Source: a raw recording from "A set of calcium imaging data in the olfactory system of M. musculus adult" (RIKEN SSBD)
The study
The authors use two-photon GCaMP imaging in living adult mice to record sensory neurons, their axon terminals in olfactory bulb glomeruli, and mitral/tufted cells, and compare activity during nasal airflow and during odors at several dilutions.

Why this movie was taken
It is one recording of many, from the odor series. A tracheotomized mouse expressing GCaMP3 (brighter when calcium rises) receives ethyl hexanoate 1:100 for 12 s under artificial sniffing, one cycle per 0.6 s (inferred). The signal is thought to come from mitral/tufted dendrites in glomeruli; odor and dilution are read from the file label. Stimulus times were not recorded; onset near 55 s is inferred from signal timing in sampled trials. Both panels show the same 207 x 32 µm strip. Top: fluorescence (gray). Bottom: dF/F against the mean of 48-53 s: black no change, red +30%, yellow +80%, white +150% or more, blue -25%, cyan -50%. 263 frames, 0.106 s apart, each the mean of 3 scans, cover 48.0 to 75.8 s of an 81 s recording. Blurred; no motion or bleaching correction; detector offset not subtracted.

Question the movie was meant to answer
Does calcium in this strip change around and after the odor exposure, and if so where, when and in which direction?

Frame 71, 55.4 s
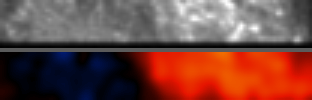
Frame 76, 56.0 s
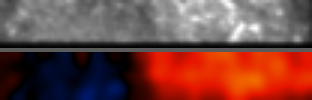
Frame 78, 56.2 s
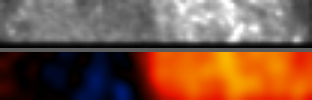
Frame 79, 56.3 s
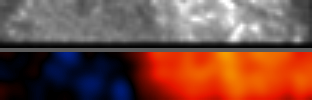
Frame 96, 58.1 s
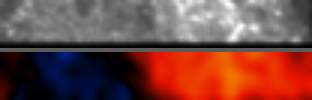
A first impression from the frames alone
Airflow-like rhythm fades in the left half during odor with almost no drop in mean calcium. Seen: the left half swung by about 5-10% every 0.6 s before odor. During early odor its mean dipped only about 3-5%, yet the notes measure its swings at less than half their former size while the right half pulsed strongly. The rhythm returned after odor. Inference: the odor removes sniff-locked drive rather than simply lowering tone, by inhibiting the receptors or by presynaptic inhibition from active neighbours. Loss of rhythm may report suppression that the mean level almost hides. Continued sniffing and breathing make movement a poor source of the earlier rhythm.

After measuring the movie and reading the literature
Neighboring glomerulus loses sniff rhythm during odor
In 4 of 4 recordings of one spot in a mouse's smell centre, one patch pulsed strongly with each sniff of a fruity odor while the patch beside it lost about half to nine-tenths of its own sniff rhythm, with little change in its average brightness, probably because it was ordinarily suppressed and stray light hid the drop.

Untested first: these four movies contain no axon recording, blank trial, drug or second odor, so mechanism cannot be decided, and all come from one field.

In clean air both halves of this strip of glomerular M/T dendrites beat gently with the artificial sniff. When ethyl hexanoate arrives the right half pulses strongly and the left half goes quiet. The first reader saw this correctly. The left rhythm falls to 16-36% of its former size in early odor in 4 of 4 trials and is at 12-54% in late odor; the pooled rhythm drops from 2.71 to 0.60%, about background, and returns to 3.36%. An added 2.7% rhythm is recovered, least precisely in trial 25. The right half keeps pulsing, so sniffing continued, and image shifts at the sniff frequency are tiny. Three-scan averaging, the same throughout, cannot erase only the left rhythm.

Several measurements are weaker. Per-cycle swings fall significantly in early odor in 4/4 trials but in late odor in only 2/4. Some odor windows overlap the lowest pre-odor ones. Post-odor background is large, so recovery rests on consistent phase. In bright detail, trial 22 keeps 70% of its early rhythm.

The mean drop really is small in the regional average (-1.2 to -3.4%), but that average misleads. The difference between bright fibers and dim pixels, which cancels any uniform background and offset, falls 17-23% in early odor in 4/4 trials and rebounds by 45-60%. Diffuse light from the bright neighbor probably masks the fall; a slight focus change is a less likely contributor. So the reader was right that the mean almost hides suppression, but the claim that odor removes rhythm rather than lowering tone is not supported. Local blocks lose their rhythm too, so cancellation between differently timed patches is not the reason.

Late in odor the regional mean is above baseline in 4/4 trials although the rhythm remains low. This looked like a separation of rhythm from mean, yet bright detail is then still 3-8% below baseline in 4/4. The far-left edge also rises most late in 4/4, suggesting drift or another structure. I lowered this novel reading to 10%.

The nearest paper opened, PMC8059884, reports that suppressed M/T calcium usually accompanies reduced glutamate input. Baseline-dependent detection of suppression, odor-altered respiratory locking and airflow-driven basal activity are also in print. What remains is one repeated example seen at sniff resolution. The likely source, Iwata et al. 2017, could not be read and may plot it. This is a reproducible new case of a known kind.

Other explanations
The first two are mechanisms within the best explanation; the rest compete with it.
1. Receptor-level inhibition of mechanosensitive or spontaneously active sensory axons. For: odor inhibition of sensory neurons is known, offset rebound. Untested: no axon movie. About half of the suppression probability.
2. Inhibition driven by active neighbors (presynaptic, or onto tufted/mitral cells). For: time course reciprocal to the right half. Untested: no drugs, and the right half need not be the source. About the other half; movies cannot rank 1 and 2.
3. Phase spreading within the area, cancelling in the average. Against: tested in 30 local blocks of about 8 x 7 um; early net local rhythm also falls, 3.22 to 1.17, 2.36 to 0.64, 2.74 to 0.16, 2.70 to 0.76% and matches the regional rhythm. Spreading between cells inside one block is not excluded. About 8%.
4. GCaMP3 floor hiding weakened pulses. Plausible contributor early; with late detail still slightly below baseline it is not excluded late either. About 7% as sole cause.
5. Spill-over from the right half. Left and right are in phase before odor, so more spill should strengthen the left rhythm. It likely masks the mean. Under 3% for rhythm loss.
6. Movement, focus, bleaching or stopped airflow: right half pulses on, shifts tiny, rhythm returns. Under 2% for rhythm loss.
7. Noise or spontaneous waning: 4/4 trials; pre-odor windows never fall to typical odor levels, though the extremes overlap. Under 2%.

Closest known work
Nearest opened: PMC8059884 (passages): glutamate and calcium imaging on M/T dendrites; suppressive M/T calcium responses nearly always come with suppressed glutamate, attributed to adaptation, receptor inhibition or loss of external tufted drive. Same: suppression of ongoing M/T drive in glomeruli. Left as new here: only that a 1.67 Hz airflow rhythm is seen fading in an area whose regional mean barely moves, in one field.
PMC6597857 (passages): artificial inhalation, clean-air responses, suppression whose detection depends on baseline; single cells, 0.25 Hz.
PMC3432043 (passages): rat M/T cells change respiration-locking type between control and odor; single-cell electrophysiology.
PMC13116878 (passages): basal glomerular activity partly airflow-driven, allowing graded odor-evoked decreases; not sniff-resolved.
PMC7335155 (passages): inhibitory odor responses in sensory neurons and axons; no sniff-rhythm test in passages read.
PMC11908152 (passages): M/T glomerular suppression grows with excitation.
PMC7378796 (passages): sniff-locking of sensory and output neurons.
PMC3610170 (passages): sniff-locked glomerular M/T signals.
Economo 2016, PMC6474342: tried, not available.

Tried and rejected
Movement, saturation and repeated frames: too small. Spill-over as source of the left rhythm: wrong direction. Phase shift of the residual (pooled -44 and -72 degrees): at background amplitude, not claimed. Phase cancellation between local blocks: not found. The tiny mean dip at face value: rejected, because offset-free contrast falls 17-23%. The late separation of rhythm and mean as a strong finding: weakened by a check. The 67.8-71 s window was not used for rhythm recovery because the offset transient dominates it. Direct reading of Iwata 2017 and Economo 2016 failed.
Processing as a cause: three-scan averaging leaves about 5.6 samples per cycle and is identical in all periods, so it cannot remove the rhythm only during odor on the left. The excerpt (48-75.8 s) leaves 7 s of baseline. dF/F scaling with an unsubtracted offset shrinks all percentages. Display gamma was inverted and 8-bit smoothing remains; raw data were not available.

